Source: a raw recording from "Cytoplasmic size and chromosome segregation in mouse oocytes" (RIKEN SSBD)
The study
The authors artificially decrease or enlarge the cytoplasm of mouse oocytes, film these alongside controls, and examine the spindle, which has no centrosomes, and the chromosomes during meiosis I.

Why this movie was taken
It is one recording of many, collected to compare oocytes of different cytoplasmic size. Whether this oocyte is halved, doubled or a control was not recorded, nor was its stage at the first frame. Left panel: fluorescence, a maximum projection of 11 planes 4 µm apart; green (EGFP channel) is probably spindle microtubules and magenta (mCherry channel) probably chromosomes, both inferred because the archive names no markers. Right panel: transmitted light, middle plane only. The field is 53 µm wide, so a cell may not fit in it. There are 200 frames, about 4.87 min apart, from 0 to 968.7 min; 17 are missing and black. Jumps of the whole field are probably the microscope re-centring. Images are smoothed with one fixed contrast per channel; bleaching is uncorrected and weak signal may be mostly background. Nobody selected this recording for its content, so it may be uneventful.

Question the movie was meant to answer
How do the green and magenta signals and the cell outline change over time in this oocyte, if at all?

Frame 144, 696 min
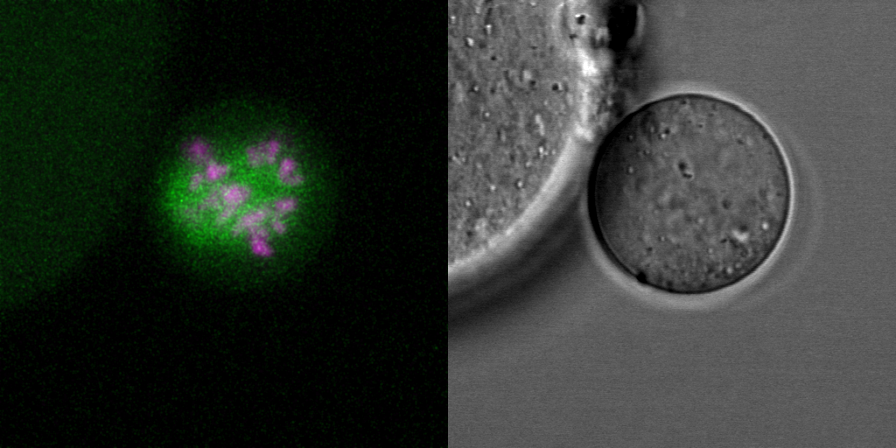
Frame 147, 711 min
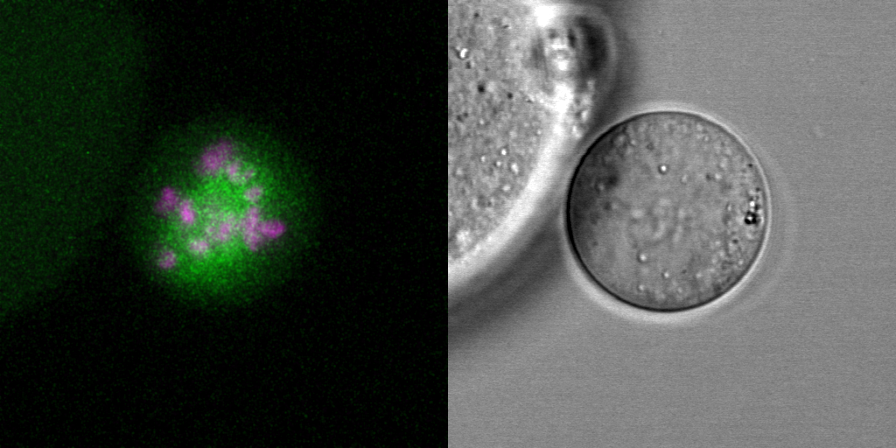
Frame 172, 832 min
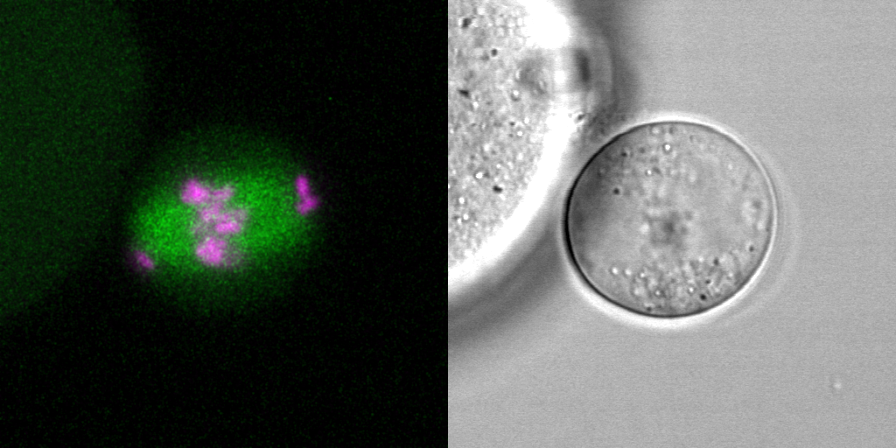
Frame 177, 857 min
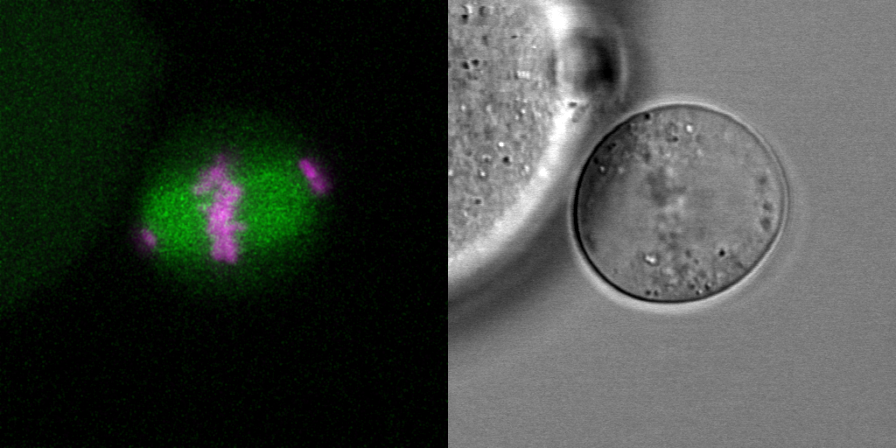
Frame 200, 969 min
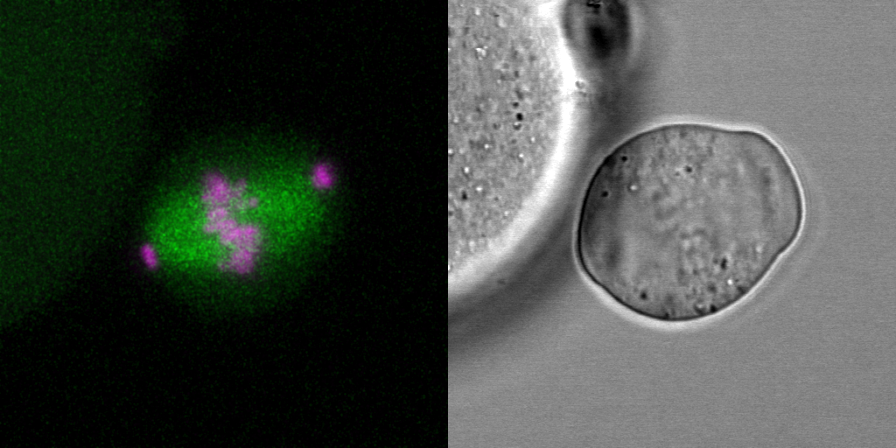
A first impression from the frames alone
The polar body maintains a bipolar, metaphase-like spindle for about five hours. Seen: two microtubule caps and an equatorial band are present by 657-662 min and again from 745 to 969 min, without a furrow, plate splitting or nuclear formation. The period between looks disordered, but a spindle of the same kind re-emerges. Established: the mouse oocyte arrests at metaphase II through Emi2 inhibition of APC/C, whereas first polar bodies usually degenerate. Inference: above some inherited volume a polar body may behave as a miniature arrested egg. An alternative is checkpoint arrest caused by its unaligned chromosomes, which needs no cytostatic factor.

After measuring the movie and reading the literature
Some polar bodies hold an egg-like spindle
In three of the four cast-off sister cells (polar bodies) of mouse oocytes that could be followed, a two-ended division spindle with chromosomes lined up at its middle lasted about four to seven hours without dividing; why it waits was not tested.

The tests that would name the cause, inhibiting the checkpoint or removing Emi2 and watching the polar body, cannot be run on recordings. What follows establishes a behaviour, not its mechanism.

When a mouse oocyte finishes meiosis I, the egg goes directly to metaphase II and waits. The question is whether its discarded sister, the first polar body, does likewise. Of five polar bodies seen in four movies, four could be followed, and three of the four held a bipolar spindle with a chromosome plate until filming ended.

In the main movie anaphase I starts at 487-492 min. By 652-657 min the polar body has a bipolar spindle, 21-24 µm long, with a band at its equator and pieces at both ends. It still has one at 969 min. Between 691 and 720 min the plate cannot be seen; the spindle was already swinging round, its projected length shortens to 17-18 µm, and it then returns to 21-23 µm. I read this as mostly tilt, but without the z stack collapse and reassembly remain possible. The safe duration is 234 min, or about 315 min with the gap. The profile that detects anaphase I finds no split in the sampled polar body frames. Pieces move from both poles to mainly one, then to one at each, so the spindle is active.

In L33 a bipolar spindle lasts about 412 min, and from about 700 min no chromosome is seen at the poles, though 8-11% of signal was off-centre at 800-850 min. In L25 a neighbour's polar body holds one for about 267 min with one chromosome at a pole, beside an egg also in metaphase. In 2014_1_31_L31 a wrinkled polar body shows no clear bipolar spindle and lyses.

Egg-type arrest, which in mouse rests on Emi2 and survives dominant-negative checkpoint proteins, would explain all three; I put it at about 0.6. Against it, two of the three carry unaligned chromosomes, as a checkpoint arrest predicts. L33 suggests that visible misalignment is not required, but it is one cell, and wrong attachments would not show. The late bulging of the main polar body leaves slow failure open. The size threshold is untested.

Maximum projection cannot create this structure, but it can hide tilt and small offsets. The nearest paper opened, PMC3690527, reports large polar bodies from symmetric cleavage, without following their spindles in the passages read. The source paper could not be read; its abstract is silent on polar bodies. Because polar body and egg share cytoplasm and timing, an egg-like metaphase is unsurprising. What is left as new is the live duration, its repeat in three of four, and one case without chromosomes at the poles.

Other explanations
(a) Spindle checkpoint arrest: fits 2 of 3 (main movie, L25), where pieces stay at poles. L33 speaks against visible misalignment as a requirement, but wrong attachments cannot be seen here and 8-11% of its signal was off-centre at 800-850 min. About 0.27 as main cause; it may add to egg-type arrest.
(b) A failing polar body with a frozen spindle: against, the spindle rotates and chromosomes change position; for, late outline bulging and lysis in another movie. About 0.08.
(c) Phototoxicity or tubulin label stabilising the spindle: the labelled oocytes complete MI anaphase, but no unlabelled or unfilmed polar body is available. About 0.05.
(d) For the gap at 691-735 min: tilt versus true collapse and reassembly. Tilt about 0.75; needs the z stack, which is not in the movie.

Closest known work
Nearest paper opened: PMC3690527. 18% (19/103) of Cdc42T17N mouse oocytes cleaved symmetrically to give a polar body indistinguishable from the oocyte. Same: a large first polar body. Differs: no spindle follow-up over time in the passages read. Left as new: live durations of a metaphase-like spindle in the polar body, in 3 of 4 followed, including one with no chromosome seen at the poles.
Others opened: PMC1794241, review of Emi2/CSF arrest, about the egg. PMC11095938, FMNL2 knockdown; counts polar bodies wider than a third of the oocyte as large, no polar body spindle follow-up in the passages read. PMC4963123, RGS2 on MII spindles and polar body, fixed cells. PMC3179692, calls polar bodies 'designed for apoptosis'. PMC7253481, MII cytoplasm supports rapid bipolarisation, in the egg. PMC12800424, half-sized embryos from symmetric MII. All were read in excerpts only. From memory, not tested: first polar body chromosomes have been used as an MII-equivalent genome, so an MII-like state is expected.

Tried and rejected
Could projection, averaging or excerpting produce it? A maximum projection of 11 planes 4 µm apart cannot invent a bipolar spindle with a mid-band in three polar bodies, but it can hide tilt, small chromosome offsets and depth-wise misalignment, so 'aligned' in L33 is weaker than 'bipolar'. No averaging over time was used. Several profiles sample frames (every 2-5 or selected frames), and black frames are missing; a brief failed division between samples is unlikely because the plate is unsplit afterwards. Bleaching: main polar body green steady. Missed anaphase: the same profile detects MI anaphase. Polar body size: Hough fits failed in L25 and 2014_1_31_L31 and varied in the others. Oocyte diameter: 54-58 µm in most frames but 54-68 µm within one movie, so halved or control was not assigned. Size script with no output: a check.

